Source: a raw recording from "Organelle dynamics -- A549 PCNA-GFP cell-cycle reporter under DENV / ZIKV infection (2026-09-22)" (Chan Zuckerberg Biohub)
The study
Live A549 human lung adenocarcinoma cells, endogenously tagged with PCNA-GFP as a cell-cycle reporter, were left uninfected (well C2) or infected with dengue (C3) or Zika virus (C4), both at MOI 5, with 28 fields per condition. The collection supports comparison of cell-cycle state and cell behaviour across conditions.

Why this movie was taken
It is one dengue field from well C3, not selected for what it shows; fields of a well can overlap, so they are not independent replicates. Left: fluorescence, white = PCNA (DNA replication foci, marking S phase). Right: label-free phase of the same field, one plane. No channel reports which cells are infected. 91 frames, 30 min apart, 3 h to 48 h after infection; infection precedes the first frame. 0.227 µm per pixel; 70,000 cells seeded per well. Fluorescence is a projection that may not span the cells' whole depth, reduced in size, with fixed contrast and gamma 0.55; the brightest parts can saturate. Bleaching, drift and focus are uncorrected. Virtual-stain channels are not shown.

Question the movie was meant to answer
Over 3 to 48 h after dengue virus was added, how do the PCNA signal, cell division and cell shape or survival behave, if they change at all?

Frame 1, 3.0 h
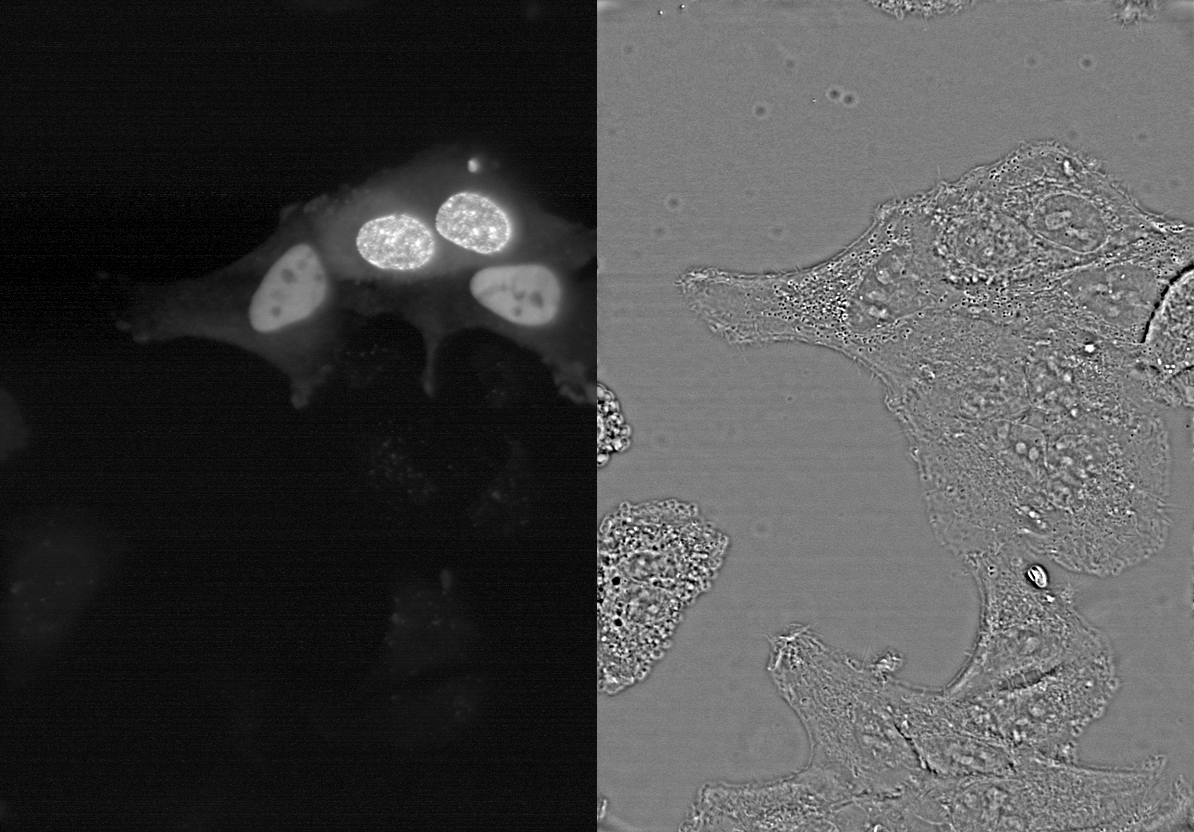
These A549 lung carcinoma cells carry GFP on PCNA, the sliding clamp that encircles DNA and tethers polymerases at replication forks. In G1 and G2, PCNA is mostly diffuse in the nucleoplasm and excluded from nucleoli; in S phase it gathers at replication sites, and in mitosis it disperses through the rounded cell. Dengue is an RNA virus that, from other work, enters through endosomes and copies its genome on remodelled ER membranes, so any effect on the host cell cycle would be indirect. The movie asks whether replication, division or survival changes as infection could advance.

At 3 h, four neighbouring cells or nuclei report clearly. Two are replicating DNA: PCNA forms dense foci through the interior and along the nuclear edge, probably mid-S phase. Their matching patterns suggest sisters or one binucleate cell. The two flanking nuclei hold even PCNA with dark nucleolar gaps, so they are in G1 or G2, which one frame cannot separate. Most other cells visible in phase have little nuclear GFP, probably because they lack or weakly express the tag, so their cycle stage is unreadable. Most cells are spread and attached; one is heavily granular with vesicles or droplets, and a rounded cell at the field edge could be mitotic or detaching. Nothing here identifies infection.

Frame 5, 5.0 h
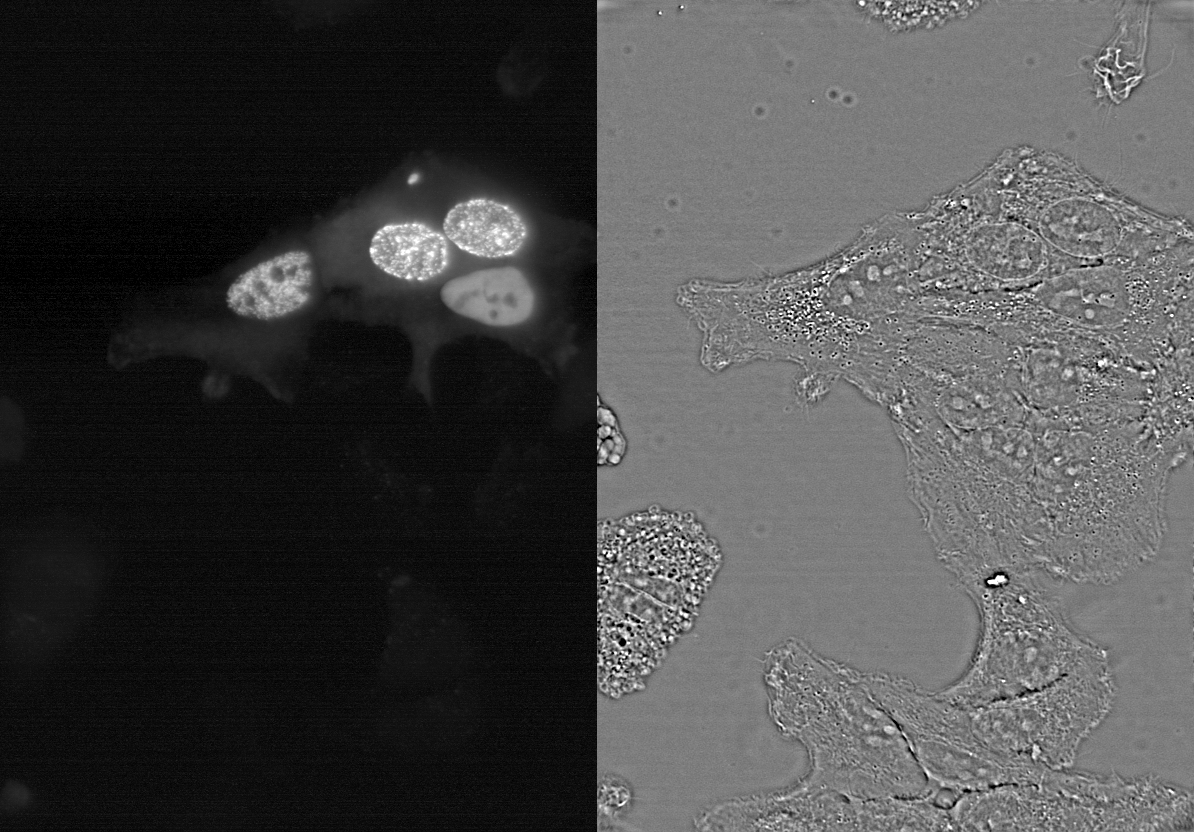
The left flanking cell has started replicating its DNA, which places it in G1 at the start of the movie. Its PCNA is even at 3.5 h, but by 4.0 h it has gathered into a dense patchwork that spares the nucleoli. This is the early S pattern, as clamps load onto many origins firing together, probably in gene-rich euchromatin. By 5.0 h the foci are finer and more evenly spread, as forks probably move into new domains. So this cell crossed into S phase after virus was added, although nothing shows whether it is infected.

The paired nuclei stay in mid-S with matching foci, now clearer along the nuclear rim. The other flanking nucleus remains diffuse, still either G1 or G2.

The rounded cell at the field edge gives way to flat, attached cells by 5.0 h, favouring mitotic exit over detachment. Another cell along the lower edge rounds up at 4.0 h, held by retraction fibres, and no longer appears round by 4.5 h, probably also a division, though daughters are not resolved.

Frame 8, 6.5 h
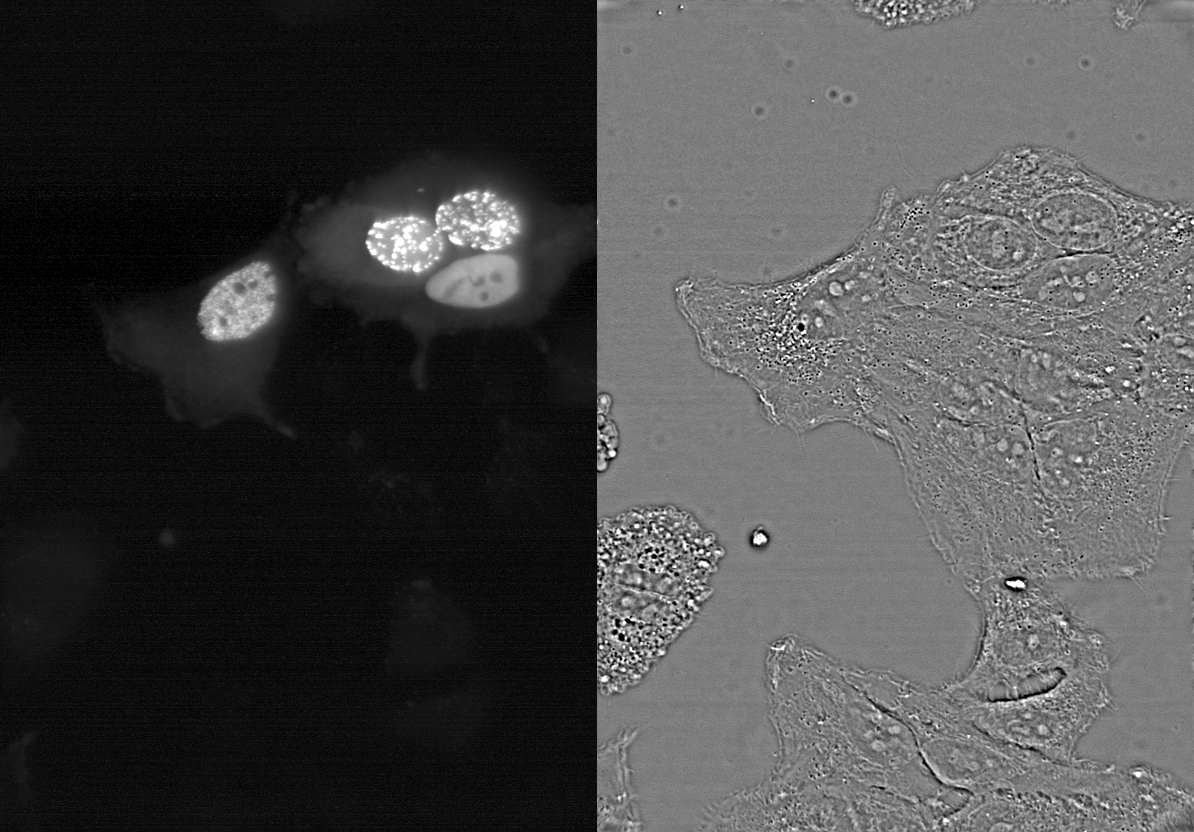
The paired nuclei move from mid to late S phase, still almost in step. Between 5.0 and 6.5 h their many fine PCNA foci give way to fewer, larger and brighter clusters, in the interior and along the nuclear edge. In other mammalian cells this marks the shift of forks into late-replicating heterochromatin, where many clamps crowd into each domain. The nucleus nearer the left flanking cell looks slightly ahead, with wider gaps between its foci. Such close timing fits a shared cytoplasm or recent sisters, but does not settle which.

The left flanking cell continues replicating, its foci becoming finer and denser around dark nucleoli, consistent with S phase advancing. It also spreads a lamella into the free space below its nucleus. The other flanking nucleus stays diffuse, still G1 or G2.

No cell clearly divides or dies here. Replication is progressing in the readable S-phase nuclei, so there is no sign of a replication block at this stage, though their infection status is unknown.

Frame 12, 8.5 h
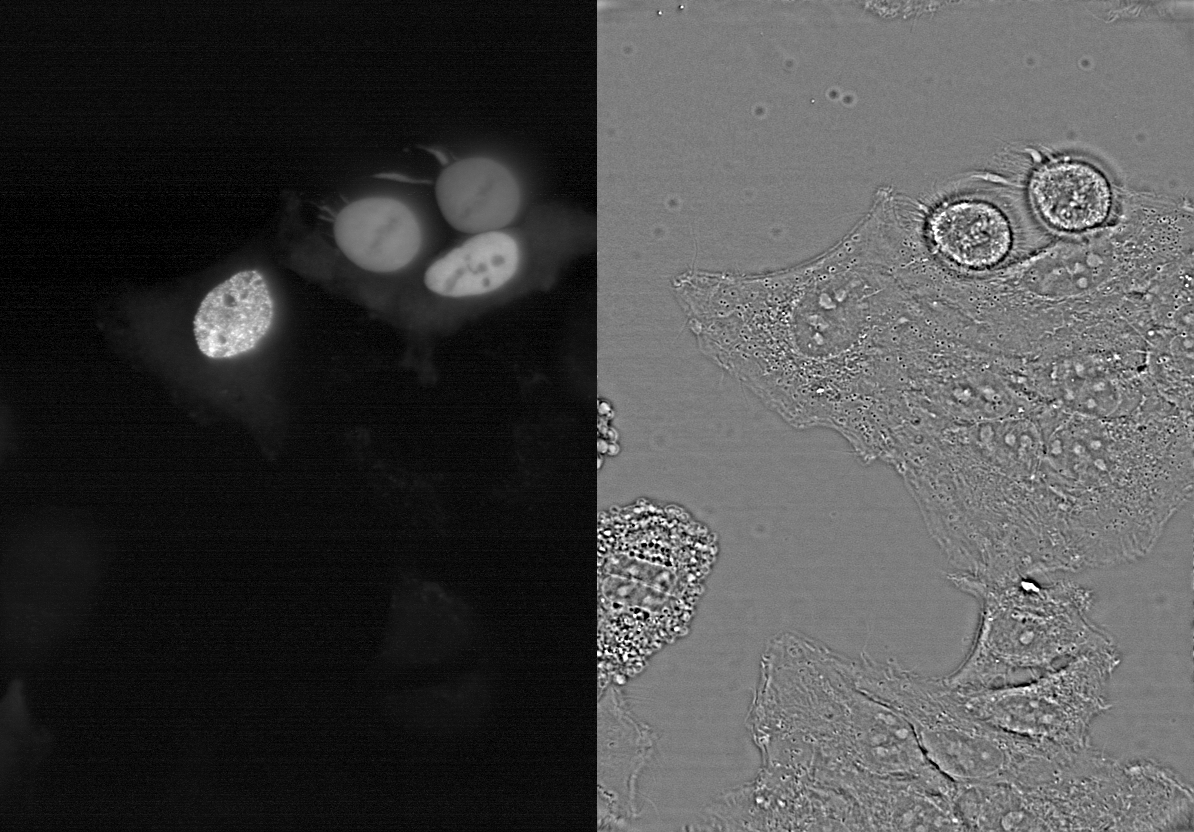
The paired nuclei finish S phase and drive their cells into mitosis within about two hours. PCNA foci vanish first in the nucleus nearer the left flanking cell, by 7.0 h, while its partner still holds late-S foci until that frame and becomes even by 7.5 h, as clamps unload from completed forks. By 8.5 h both cells have rounded on retraction fibres. Their PCNA now fills the dimmer, enlarged cell bodies, as expected after nuclear envelope breakdown, and a dark band across each probably marks chromosomes aligned at metaphase, which exclude PCNA.

Two separate round cells argue against one binucleate cell; their synchrony suggests sisters. G2 looks brief, roughly 1 to 2 h from loss of foci to mitosis, close to the 2 h measured in HeLa cells (PMC3447815), so no DNA-damage or G2 checkpoint is holding them, infected or not.

The left flanking cell is still in S phase, with slightly coarser clusters along its nuclear edge, probably nearing mid-S. The other flanking nucleus stays diffuse, in G1 or G2.

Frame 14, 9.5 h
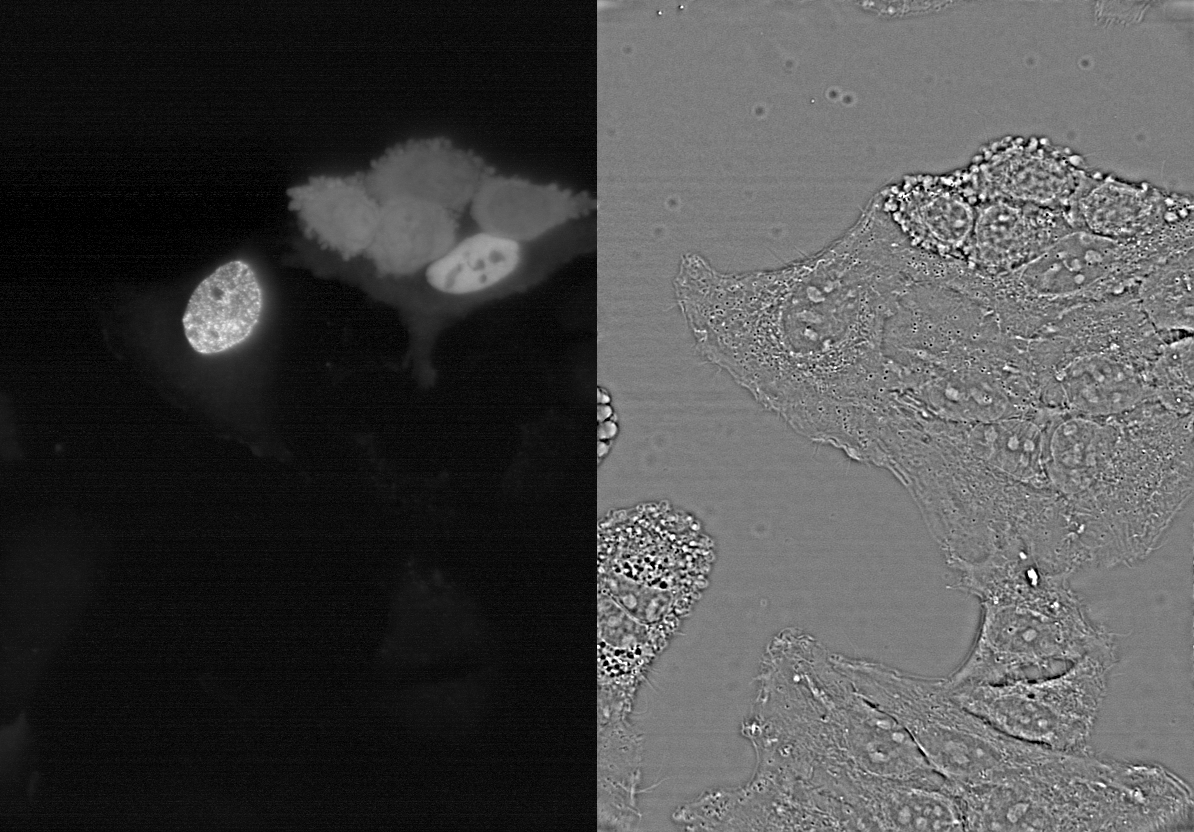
Both mitotic cells complete division, giving four daughters and confirming that the dark bands at 8.5 h were metaphase plates. By 9.0 h each cell has split into a pair that moved apart perpendicular to its plate, so anaphase and furrowing took under 30 min, with no spindle-checkpoint delay evident. The daughters' outer edges bleb, as actomyosin cortex commonly does when it relaxes away from the furrow. By 9.5 h they have flattened and reattached in a cluster with small blebs remaining, which argues for normal mitotic exit rather than apoptosis. Phase already outlines their nuclei, but PCNA still fills the whole cell, probably because the re-forming nuclei have not yet imported most of it.

The left flanking cell, about 5.5 h into S phase, now shows a sharper necklace of foci along the nuclear edge, consistent with mid-S. The other flanking nucleus remains diffuse. Division is succeeding here at 9.5 h, though infection status is unknown.

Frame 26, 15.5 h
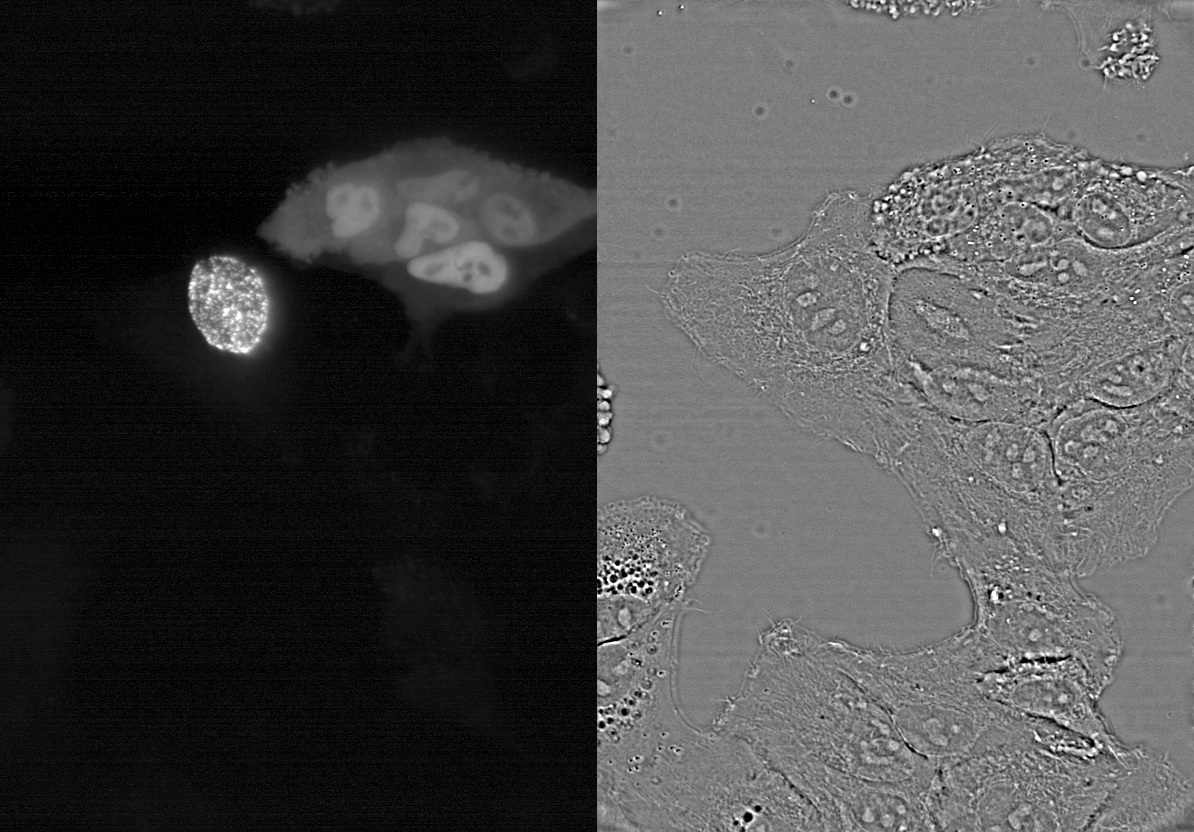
The four daughters rebuild nuclei and settle into G1, but incompletely. Nuclear PCNA rises above the cytoplasm by 10.5 h in some daughters, and all four nuclei are discernible by 12.5 to 13.5 h, probably as re-formed pores import it. They show no foci, so none has visibly begun S phase. At 13.0 h the left daughter's nucleus holds only about twice its cytoplasmic PCNA level, and even at 15.5 h several nuclei are bent or lobed and the cluster's outer edge still blebs. Crowding or incomplete respreading could explain this, since bent nuclei and cytoplasmic PCNA also follow division in uninfected cells of this experiment; an infection effect is possible but untested.

The left flanking cell moves from mid to late S: its fine foci coarsen into bright, separate clusters by 14.5 to 15.5 h. It has replicated for at least 11.5 h, a long but advancing S phase rather than a block.

The other flanking nucleus keeps almost constant PCNA without foci. After 12.5 h this favours a long G1 or arrest in G1 or G2 over an ordinary brief G2.

A blebbed body reaches in at the upper field edge at 15.0 to 15.5 h, as others did at 5.0 and 9.0 h, more like the edge of a cell protruding and retracting than a death.

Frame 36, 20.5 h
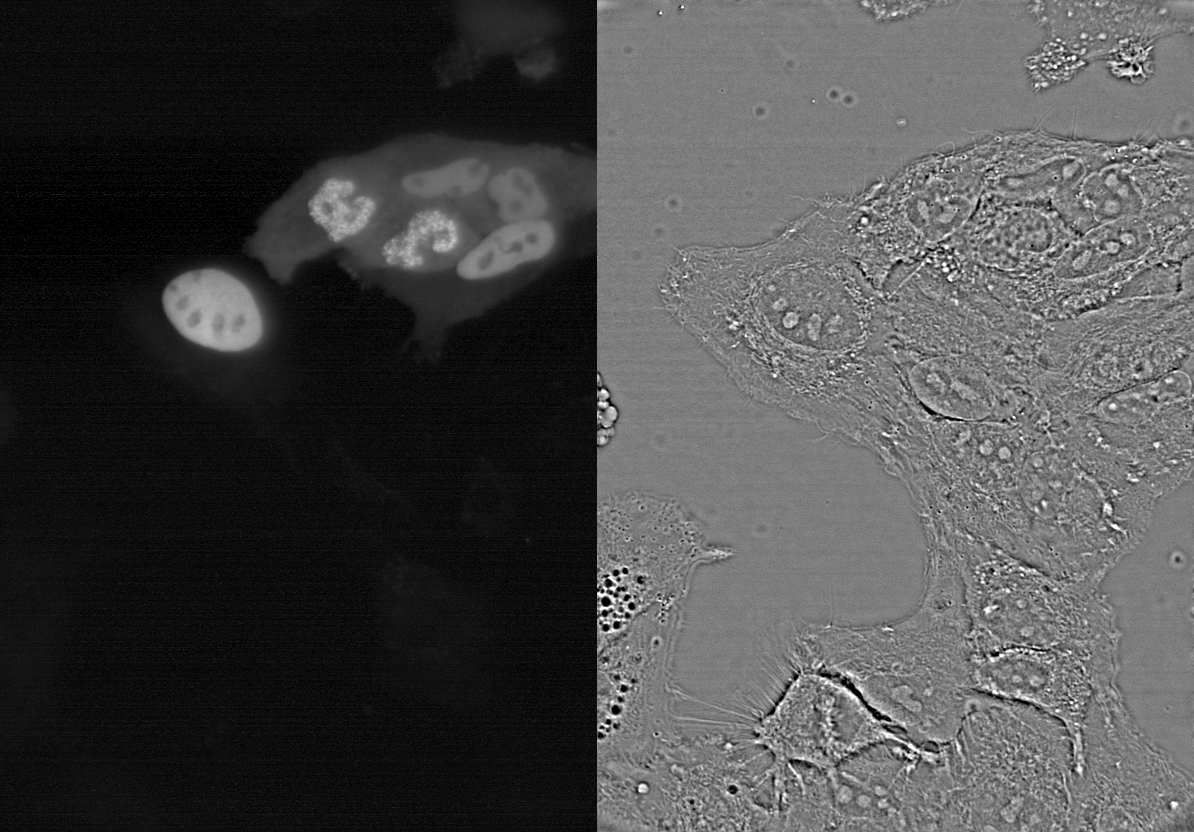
The left flanking cell finishes replicating its DNA and enters G2. Its PCNA gathers into fewer, larger clusters, typical of late heterochromatin, then at 19.0 h only scattered bright foci remain over a rising diffuse pool. By 19.5 h almost all are gone, as the last forks finish and clamps unload. S phase lasted about 15 h, twice the 7 h reported in HeLa (PMC3447815), but an uninfected cell in this experiment replicates for at least 17 h, so this length alone is no sign of viral delay.

Two of the four daughters enter S phase, one by 18.0 h and the other by 19.0 h, each with fine foci around nucleoli. Their G1 lasted roughly 9 to 10 h, so these bent nuclei are cycling rather than arrested. The cluster's blebbed edge also flattens, favouring slow respreading. The other two daughters and the second flanking nucleus stay diffuse; the latter's long G1 or arrest remains unresolved.

Unlabelled cells probably still divide: one briefly rounds at 16.5 h, and another contracts on retraction fibres at 20.5 h. The blebbed body at the upper edge keeps changing shape and now adjoins spread cytoplasm, so it belongs to a living, moving cell.

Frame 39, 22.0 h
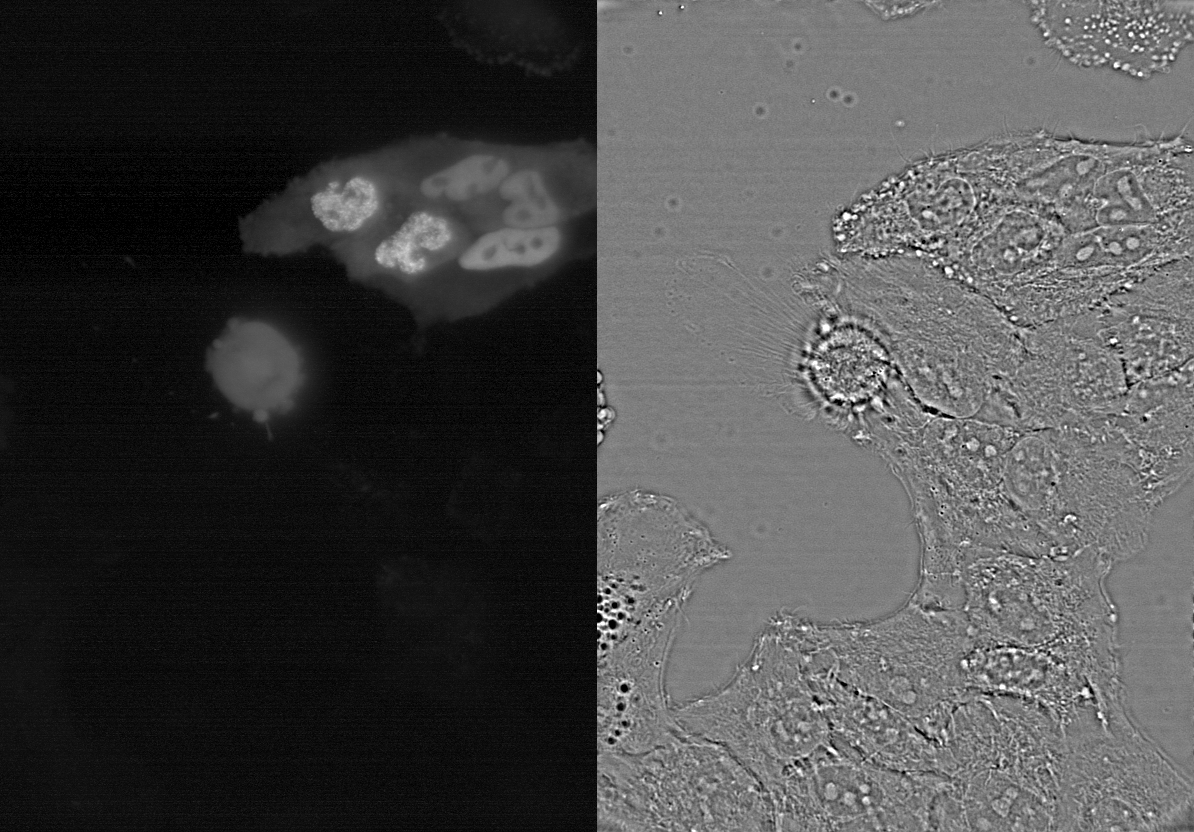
The left flanking cell moves from G2 into mitosis. At 21.0 h its nucleus still has sharp nucleolar gaps. By 21.5 h these have faded and PCNA is mottled, as expected in prophase when nucleoli disassemble and condensing chromatin displaces PCNA. By 22.0 h the cell has rounded on long retraction fibres and PCNA fills it more dimly, so the nuclear envelope has broken down. No chromosome plate is seen edge-on, so it is in prometaphase or in metaphase with the plate viewed face-on. G2 lasted only about 2 h, so the long S phase led to no lasting checkpoint arrest.

Unlabelled cells also divide. The one contracting at the lower edge is two bodies by 21.0 h, then flattens; another below the cluster rounds with an apparent chromosome plate at 21.0 h and is respreading by 22.0 h.

Two of the four daughters remain in S phase, their foci filling more of the nucleus, while the other diffuse nuclei do not change. The blebbed material at the upper edge spreads into a flat, granular lamella, the mark of an attached, living cell.

